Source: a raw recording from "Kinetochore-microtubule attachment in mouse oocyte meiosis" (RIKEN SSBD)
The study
The authors ask how the stability of kinetochore-microtubule attachments is regulated in space and time during meiosis I in mouse oocytes, and what part Aurora B/C kinases play.

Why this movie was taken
It is one of a set of recordings of oocytes expressing an H2B-tagged (chromatin-targeted) FRET sensor of Aurora B/C activity, apparently made to follow the sensor with the Aurora inhibitor AZD1152. The archive says 500 nM was added 1.5 h after nuclear envelope breakdown, but the frame of addition is not recorded and the set may include untreated controls, so this oocyte's treatment is unsure. Left: confocal fluorescence, maximum projection of 5 planes 5 µm apart; green is the donor channel, magenta the acceptor channel. They are scaled separately, so hue is not a calibrated ratio; bleaching is uncorrected. Right: transmitted light, middle plane. 47 frames, about 5.03 min apart, 0 to 231.3 min; the stage at time 0 is not recorded. 0.119 µm per pixel, field 30 µm. Whole-field jumps are probably microscope re-centring. Images are smoothed, with fixed contrast.

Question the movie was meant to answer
Does the sensor signal on the chromosomes change over time or with the inhibitor, and how are the chromosomes arranged meanwhile?

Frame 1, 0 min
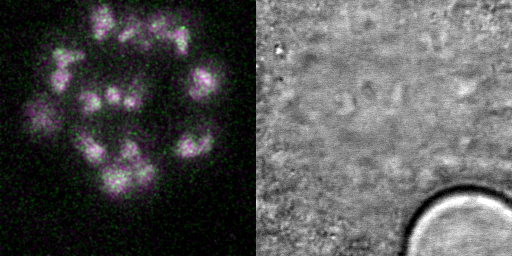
The oocyte is in meiosis I, probably early prometaphase, with its chromosomes condensed but not yet gathered at a spindle equator. A mouse oocyte carries 20 bivalents, each a pair of homologues held together by crossovers and cohesion. After nuclear envelope breakdown, microtubules from many acentriolar organizing centres build a spindle, and kinetochores capture them over several hours. In earlier work, Aurora B/C destabilized wrongly attached kinetochore microtubules by phosphorylating outer-kinetochore proteins, while also supporting chromosome organization and checkpoint signalling.

The H2B-tethered sensor reports the balance between Aurora B/C and opposing phosphatases on chromatin; in the usual design of such sensors, phosphorylation lowers FRET, raising donor relative to acceptor. AZD1152, if added here, should shift it the other way.

Here separate bivalents and small clusters lie around a region about 20 µm across, with three near its middle. This could be a shell or a ring seen roughly along the spindle axis, since the projection flattens depth. No nuclear rim shows in transmitted light, and the cytoplasm among the chromosomes is smoother than the granular cytoplasm beyond, consistent with a broken-down nucleus and a forming spindle that excludes organelles. Microtubules are unlabelled. Donor and acceptor both mark every chromosome, giving a starting point but not an activity level. The large round body nearby is probably injection oil.

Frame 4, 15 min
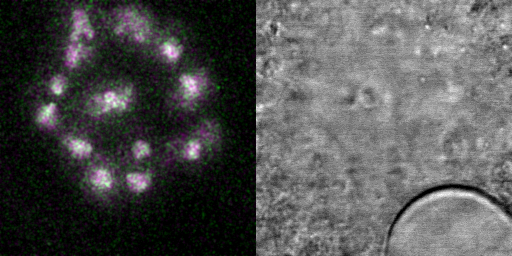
Bivalents are being rearranged locally without congressing: after 15 min they still surround an open centre of about the same size. Three inner bivalents, separate at the start, draw together stepwise, the right-hand pair by 5 min and the third by 15 min, although part of this may be overlap in depth. Around the periphery, the lower group resolves into separate bivalents, and others shift by roughly 1–3 µm. Probably, kinetochores and chromosome arms are being pulled and pushed by short-lived microtubule contacts, motors and the growing spindle, rather than held by stable end-on attachments.

The inner bivalents show as small bodies in mid-plane transmitted light, which suggests they lie at middle depth and favours a ring with some chromosomes inside over a hollow shell. In other mouse oocytes, such a ring, the prometaphase belt, encircles the spindle before chromosomes move inward to the plate.

Donor and acceptor remain mixed on all chromosomes with no consistent shift, so there is no visible sign of changing Aurora B/C activity.

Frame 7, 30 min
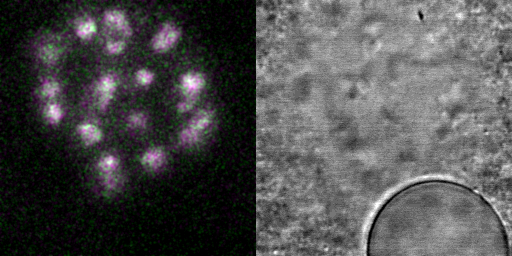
The bivalents are still in prometaphase and still being rearranged. The inner group, which had drawn together by 15 min, is now coming apart. One compact bivalent begins to separate at 20 min and by 30 min lies about 4–5 µm from the others, which stay together as an elongated pair. The earlier gathering was therefore temporary, not a first step toward a plate. A bivalent from the lower side shifts inward by about 1 µm relative to its outer neighbour and dims at 30 min, probably because it moved in depth.

Around the periphery, the merged upper-left group resolves into separate bivalents, but the outer ring keeps its width. Such reversible, individual movements fit kinetochores and arms making and losing microtubule contacts, although the forming spindle could also be pushing them. More occupants in the interior make a simple open ring less convincing, and a flattened shell remains possible.

Donor and acceptor stay mixed on every bivalent, with no consistent change in Aurora B/C readout.

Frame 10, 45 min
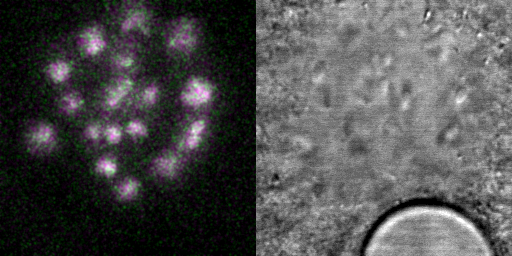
Individual bivalents are now leaving the periphery for the interior, although the group as a whole does not contract. Between 30 and 45 min, members of the left and upper peripheral pairs shift inward, widening the gaps to their partners from roughly 3 µm to 5 µm, while the other left bivalent stays at the edge. A lower-left body elongates at 35 min, becomes two-lobed at 40 min and appears as two spots about 2 µm apart by 45 min. These could be two bivalents that had overlapped, or one bivalent stretched as its homologues are pulled apart.

In the middle, the bivalent that had moved away returns by about 1 µm, so that separation was partly temporary. Probably, microtubule contacts and motors are drawing some bivalents into the spindle. Seen end-on, early filling of a prometaphase belt would look like this, but a turning shell or focus drift could contribute.

Donor and acceptor still overlap on all bivalents without a consistent shift, so no change in Aurora B/C readout is evident.

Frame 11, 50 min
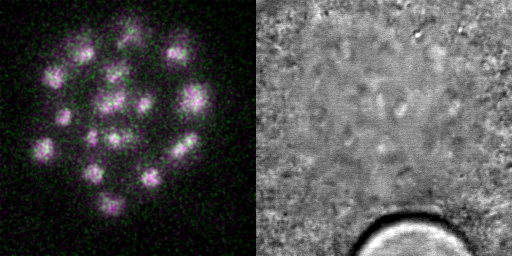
Prometaphase rearrangement continues, with bivalents turning and shifting individually but not yet forming a plate. Most of the shift shared by all chromosomes, about 1.4 µm, is probably field movement, since the oil body moves in the same direction.

Relative to that shift, the right-hand member of the lower-left pair closes on its inner neighbour, from about 2.7 to 1.7 µm, while that neighbour dims, probably by moving in depth. The pair's own gap widens slightly, which weakly favours two independent bivalents over one stretched bivalent. At the lower right, a two-lobed body swings round by roughly 30° or more with its lobes still about 1.7 µm apart. It could be a bivalent being reoriented by contacts on its two homologues, or an overlapping pair.

An upper-right bivalent moves inward and, like one at the lower right, becomes more compact, which may only reflect better focus. The outer group keeps its width, and the donor-acceptor mixture shows no consistent shift.

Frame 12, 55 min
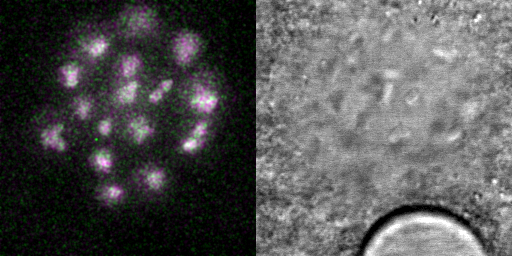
Prometaphase continues with bivalents rotating and shifting individually, and paired lobes can now be seen within one of them. The compact inner bivalent on the right has become two lobes about 2 µm apart. Since it had looked single, the lobes are probably its two homologues, turned into the image plane or pulled apart by opposing microtubule forces; rotation alone could suffice, so this is not proof of biorientation. The similar lower-right body keeps its two lobes but swings back by about 10–20°, undoing part of its last turn. A single bivalent becomes more plausible there, and one that is rocking rather than settling on an axis.

The right-hand member of the lower-left pair now forms one irregular mass with its inner neighbour, while its former partner is left about 4 µm away. This strengthens the case for two independent bivalents. The outer left body now shows several arms, suggesting reorientation or overlap.

The shared displacement is mostly field movement, as the oil body moves too. The outer group neither contracts nor forms a plate, and donor and acceptor show no consistent shift.

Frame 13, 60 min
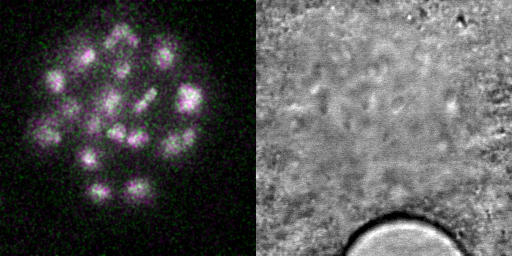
Prometaphase rearrangement continues: contacts between bivalents are lost as quickly as they form. The irregular mass right of the lower-left bivalent has resolved into two compact bodies about 2.4 µm apart, so the 55 min gathering was probably temporary contact or overlap in depth. Tracking through five minutes is not certain, however.

The inner two-lobed bivalent keeps its length (about 3.5 µm) and direction, while its lobes now join as a straight rod. This fits linked homologues under some opposing pull, although two frames cannot establish stable biorientation. The lower-right body reverses its swing, turning by roughly 30° the other way while its inner lobe blurs. Such rocking shows that its homologues are not held in a fixed orientation.

After allowing for the movement shared with the oil body, the upper bivalents lie about 1–2 µm closer to the lower ones. This could be early inward movement, but the top body sharpens into a lobed arch and mid-plane detail changes, so refocusing or tilt could explain it. No plate has formed, and donor and acceptor show no consistent shift.

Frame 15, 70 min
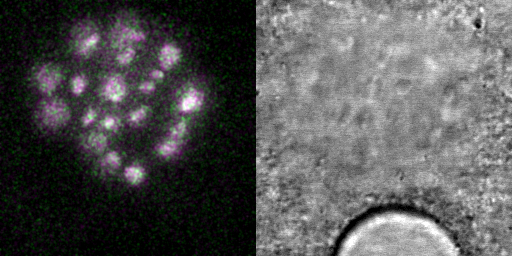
The bivalents are still in prometaphase, but the group is drawing inward and begins to shorten along one axis. The two lowest bivalents close from about 4.5 to 2.1 µm apart by 65 min, then sit about 3 µm apart, as the left one moves inward. The top-to-bottom span falls from about 19 to 16.5 µm and holds at 70 min, while the width stays near 17 µm. Because bivalents move relative to one another, field drift cannot explain this. Microtubule forces may be drawing edge bivalents inward, but a tilting belt or shell would also look shorter, and several left and upper bivalents blur as others sharpen, so depth changed too.

At 65 min the elongated bivalents lie roughly parallel on one oblique axis, about the axis the inner rod has kept since 55 min, though less clearly so at 70 min. The rod's lobes stay about 1.8–2 µm apart. A common direction is a first hint that opposing forces act along one spindle axis, without proving biorientation. By contrast, the lower-right body swings back by about 20° by 65 min and further by 70 min. No plate has formed, and donor and acceptor show no consistent shift.

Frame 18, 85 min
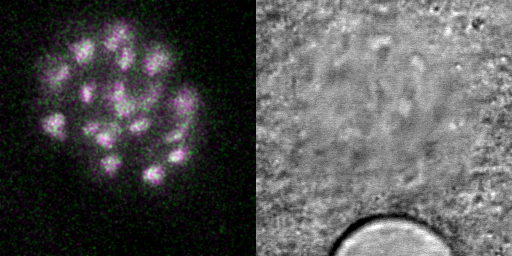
The bivalents are still in prometaphase, exchanging neighbours faster than they gather, yet many elongated ones now hold a common direction. In all three frames from 75 to 85 min they lie mostly along one oblique axis, close to the one seen at 65 min. Probably a spindle axis has begun to form and pulls homologues along it, although overlapping bivalents can mimic rods.

Two left bivalents nearly touch at 75 min, then part to about 5 µm. The closing of the two lowest bivalents also reverses: by 80 min they are again about 5 µm apart, with one shifted toward the lower-right group. Such reversals fit short-lived microtubule contacts. Even so, the group narrows from about 17 to 15.5 µm, stepwise, while its height stays near 16 µm; this is probably slight inward movement, or tilt.

The compact central body becomes two-lobed by 75 min, and its lobe axis turns by more than 60° between 80 and 85 min. This is either a bivalent still reorienting or an overlapping pair. The inner rod blurs into a faint streak, so it has probably moved in depth.

The lower-right body now resolves into two separate elongated bodies over 2 µm apart, so two bivalents are likelier than the single one favoured at 55 min. No plate has formed, and donor and acceptor show no consistent shift.

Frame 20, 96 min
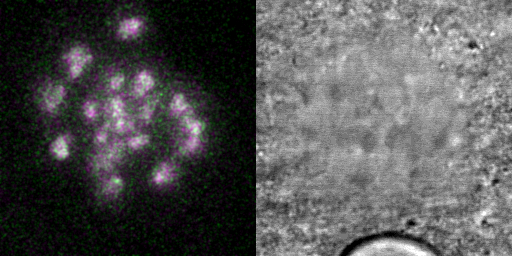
The bivalents are still in prometaphase, and the group is separating into a tighter interior and one stray outer member. The topmost bivalent travels outward in two steps: its distance from the neighbour below grows from about 3 to 4.4 µm by 91 min and about 7 µm by 96 min. It moves against the shift shared with the oil body, so field movement cannot explain this. Meanwhile the upper-right bivalent closes on the central body, from about 6 to 4.7 µm, all by 91 min.

Probably, motors and microtubules are carrying some bivalents inward while one is drawn toward a pole or pushed out along its arms; without labelled microtubules I cannot tell which.

The slight narrowing noted at 85 min therefore did not last: the group is again about 18–19 µm tall and 17 µm wide. The lower bivalents blur and mid-plane detail fades, so tilt or depth change contributes. No plate has formed, and donor and acceptor show no consistent shift.

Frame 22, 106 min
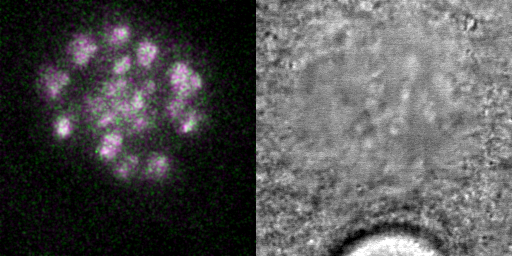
The bivalents are still in prometaphase, and the outward excursion of the topmost one has reversed. It returns in two steps, from about 6.7 µm to 5.0 and then 3.9 µm from its neighbour below, partly because that neighbour also moves outward. A microtubule or motor pull that is made and then lost would give such a round trip, and the bivalent was not lastingly captured at a pole. The two lowest bivalents also approach again, from roughly 6 to 4 µm, while the right-hand chain splits into two pairs by 101 min.

The group is therefore shorter, about 15 µm between top and bottom bivalents, but still about 16.5 µm wide, with an outer ring around a crowded interior. This weakens the 96 min idea of a tightening interior with strays. Most inner bivalents blur by 106 min, and the oil body defocuses too, so a focus change accounts for part of this. No plate has formed, and donor and acceptor show no consistent shift.

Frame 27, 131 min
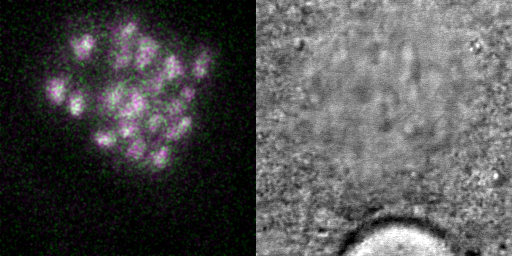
The bivalents remain in prometaphase, still swapping neighbours while the interior slowly fills and the outline barely contracts. At 116 min they resolve into roughly 20 bodies, the number expected if every bivalent is still intact. Several form an oblique row across the middle, but the row is lost by 126 min, so it was chance alignment or brief ordering along spindle microtubules, not a lasting plate. Many elongated bodies still point the same oblique way at 121 and 131 min, so some axial order outlasts the exchange of neighbours.

The upper-right pair parts from about 2 to 3.5 µm by 121 min and stays there, while the lower-left bivalent closes on its left neighbour stepwise, from about 5 to 3 µm. The two-lobed lower body splits to almost 3 µm, so overlapping bivalents are likelier than stretched homologues. These moves probably reflect changing microtubule contacts.

The group stays about 15 by 17 µm, but the share of chromatin signal within 7 µm of its centre rises from about 59% to 68%. Lacking a plate says nothing yet about Aurora B/C inhibition, because time since nuclear envelope breakdown is unknown. Donor and acceptor show no consistent shift.

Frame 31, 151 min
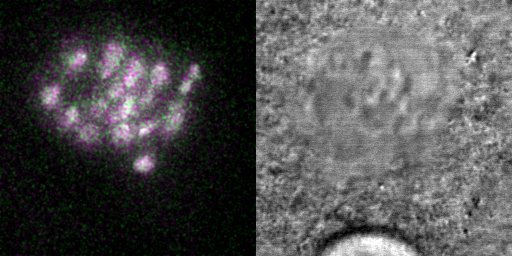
The bivalents are still in prometaphase, and the orientation that many have shared for more than an hour becomes steeper and easier to see. At 141–146 min several inner and upper bodies and the right-hand two-lobed rod lie roughly parallel on a steep oblique axis, which eases back somewhat by 151 min; the rod keeps its lobes about 2.2 µm apart from 136 to 151 min. Probably a more bipolar spindle is pulling linked homologues toward opposite poles. If so, the spindle axis lies partly in the image plane, which weakens the earlier end-on view.

The group also shortens roughly along that axis, from about 15 to 13 µm, while its width stays near 17 µm. Narrowing along the direction of pull is what gathering toward an equator predicts. The lower-left bivalents close up stepwise, from about 5 to 3 µm, as the lower edge moves inward, leaving the lowest bivalent about 4 µm outside. This could be early congression with one straggler, although a tilting belt would also look flatter, and earlier shortening reversed. No tight plate has formed, and donor and acceptor show no consistent shift.

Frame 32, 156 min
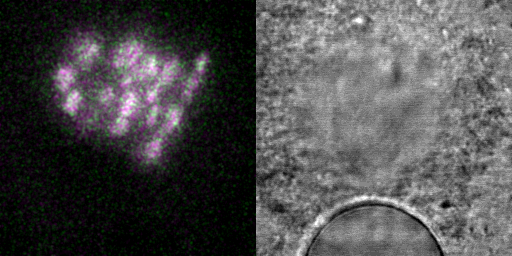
The bivalents' shared orientation persists and spreads, strengthening the case for a bipolar spindle lying partly in the image plane. The two left peripheral bodies, rounded at 151 min, are now short rods along roughly the same steep axis as the inner and right-hand ones. The right-hand rod's lobes part from about 2 to 3 µm with a thin link between them, probably homologues stretched by opposing pull; overlapping bivalents remain possible, and this is not evidence of anaphase.

The straggler is less isolated: it and the body above it close from about 6 to 4.5 µm, joined by faint signal along that axis. Because much of the straggler's displacement is shared by other bivalents, the upper body accounts for much of the closing. A large focus change, with field movement near the rod axis, may exaggerate lengthening. The group remains broad, without a tight plate, and donor and acceptor show no consistent shift.

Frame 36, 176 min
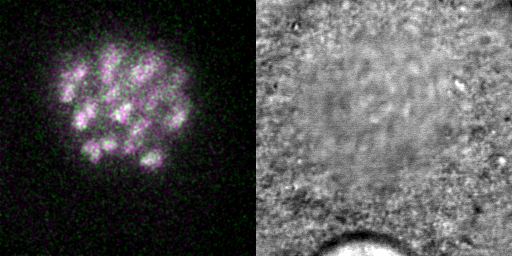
The bivalents remain in prometaphase, and the array becomes rounder: its long side draws in from about 18 to 16 µm while its height stays near 15 µm. The flattening that hinted at congression is therefore lost, but by compaction across the array rather than by spreading apart. The lower-left bivalents also move toward the straggler's level by 176 min. Many bivalents still share an orientation, on an axis roughly 15–20° shallower at 171–176 min than at 156 min. A bipolar spindle that is itself turning could do this, although focus and tilt also change.

The right-hand rod's lobes draw back from about 3 to just over 2 µm by 161 min, hold, then blur. Its stretch was therefore temporary or exaggerated by overlap, which weakens the case for steady opposing pull. The straggler parts again from the body above, to about 6 µm, so their approach probably reflected unstable microtubule contacts or depth movement. Donor and acceptor show no consistent shift.

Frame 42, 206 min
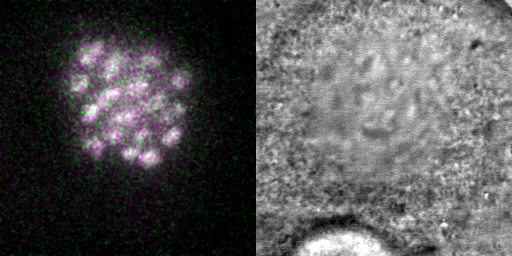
The bivalents are still in prometaphase and keep their shared orientation, whose axis becomes shallower still by 201–206 min. Several inner bodies lie parallel from 186 min onward, and one central rod about 3.5–4 µm long persists to 201 min. This supports a bipolar spindle pulling on linked homologues, though overlap could lengthen the rod.

At the upper right, a faint bivalent resolves by 191 min into two lobes about 2 µm apart, then looks compact by 206 min; its homologues probably turned out of view or relaxed. The straggler is no longer isolated: the body above it closes from about 6 to 2.6 µm by 186 min, then varies between about 3 and 5 µm.

The array stays rounded, about 15 µm across, inside an organelle-poor zone that is also nearly round. From 186 min the oocyte's surface shows about 19 µm from the array's centre, so the spindle is now off to one side of the cell. At least 206 min have probably passed since envelope breakdown, as no nucleus was visible at the start. In other mouse oocytes chromosomes are aligned by 5 h (PMC12457643), so a missing plate is not yet evidence of delay. Donor and acceptor show no consistent shift.

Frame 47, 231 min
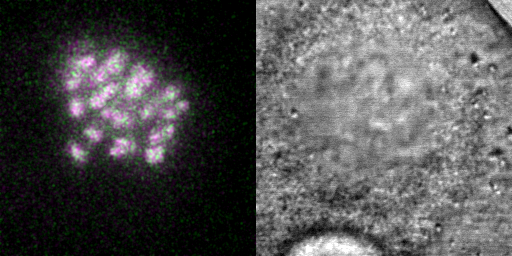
The bivalents end the recording still in prometaphase, with neither a clear plate nor anaphase. The array stays about 13–14 µm across, while single members keep changing neighbours. The lowest bivalent parts from its left neighbour, from about 2 to 4 µm, mostly in the last 5 min, and nears the right-hand rod, probably through changing microtubule or motor contacts.

Inner bodies still lie roughly parallel, at their shallowest around 216–221 min. By 231 min that order is weaker: the upper ones are steeper, while a lower central body tilts the other way. The right-hand rod shows two lobes about 2 µm apart. Linked homologues are thus probably under opposing pull, but from a spindle that turns or is imperfectly ordered; focus changes contribute, and a plate tilted toward the viewer would look broad.

The oocyte's surface is now nearer, about 18 µm from the array's centre rather than 19 µm, which fits a spindle nearing the cortex. In other mouse oocytes chromosomes are aligned by about 5 h after envelope breakdown (PMC12457643). At least 3.9 h have probably passed here, so slow congression cannot be claimed. Donor and acceptor show no consistent shift, so the movie gives no sign of Aurora B/C activity falling while it was recorded.

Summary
This mouse oocyte spends the whole recording in prometaphase of meiosis I. Its bivalents, linked pairs of homologues, are probably moved by microtubules and motors of a forming spindle, but microtubules are unlabelled. At 0 min the bivalents lie around a partly filled region about 20 µm across. They approach, part, turn and exchange neighbours throughout, and one travels outward and back (91–106 min). Order nevertheless builds up. At 55–65 min the group draws inward, and from about 65–75 min many elongated bivalents share one oblique axis, most clearly at 156 min, suggesting a spindle axis along which homologues are pulled. About 20 bodies resolve at 116 min, fitting the expected bivalent number. The axis becomes shallower after 171 min and the order is weaker at 231 min. The array's overall diameter falls from about 21 to 14.5 µm, slowly and with few reversals, without a clear plate or anaphase. Tilt and focus affect these projected widths, and a plate tilted toward the viewer would look broad.

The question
The movie answers this in large part. For chromosome arrangement, a broad ring or shell (0, 50 min) becomes a more compact, partly aligned array (151, 231 min). For the sensor, the background-corrected acceptor-to-donor ratio over all chromosomes stays level, rising about 2% between the first and last half hour, and a sustained change of 5% would have been seen. In two other oocytes of the set the same ratio roughly doubles in the first 40–50 min as the donor falls and the acceptor rises. That is the direction expected if the sensor loses phosphate, because phosphorylation lowers FRET in this sensor family (PMC4798973). Aurora B/C activity on chromatin therefore shows no such fall here. The oocyte may be untreated, inhibited before recording began, or carrying an unresponsive sensor; treatment records are needed to choose. The level of activity, and changes confined to kinetochores, remain unknown.

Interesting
1. Bivalents share an orientation long before any plate forms (from about 65–75 min), and from about 65 to 156 min the array is narrowest along nearly the same axis. In other mouse oocytes homologues are stretched as the spindle elongates, earlier in its inner region (PMC12457643). Confidence is moderate, since overlap can mimic rods. Labelled kinetochores and microtubules, with cold treatment to reveal stable attachments, would test it.

2. The chromosome array and oil body shift relative to each other by about 16 µm between 0 and 231 min, mostly sideways, while the array stays near the field centre. The cell surface enters view from 186 min and comes about 1 µm nearer the array by 231 min. Both fit a spindle migrating toward the cortex, though the oil could drift too. Confidence is high for relative displacement, moderate for migration. Imaging the whole oocyte, with and without actin disruption, would separate these.

3. One bivalent moves outward about 4 µm and mostly returns (91–106 min). This could be a transient poleward attachment or an arm-directed push. Confidence is moderate for the excursion, low for its cause. Faster imaging of kinetochores and poles, with chromokinesin depletion, would help.

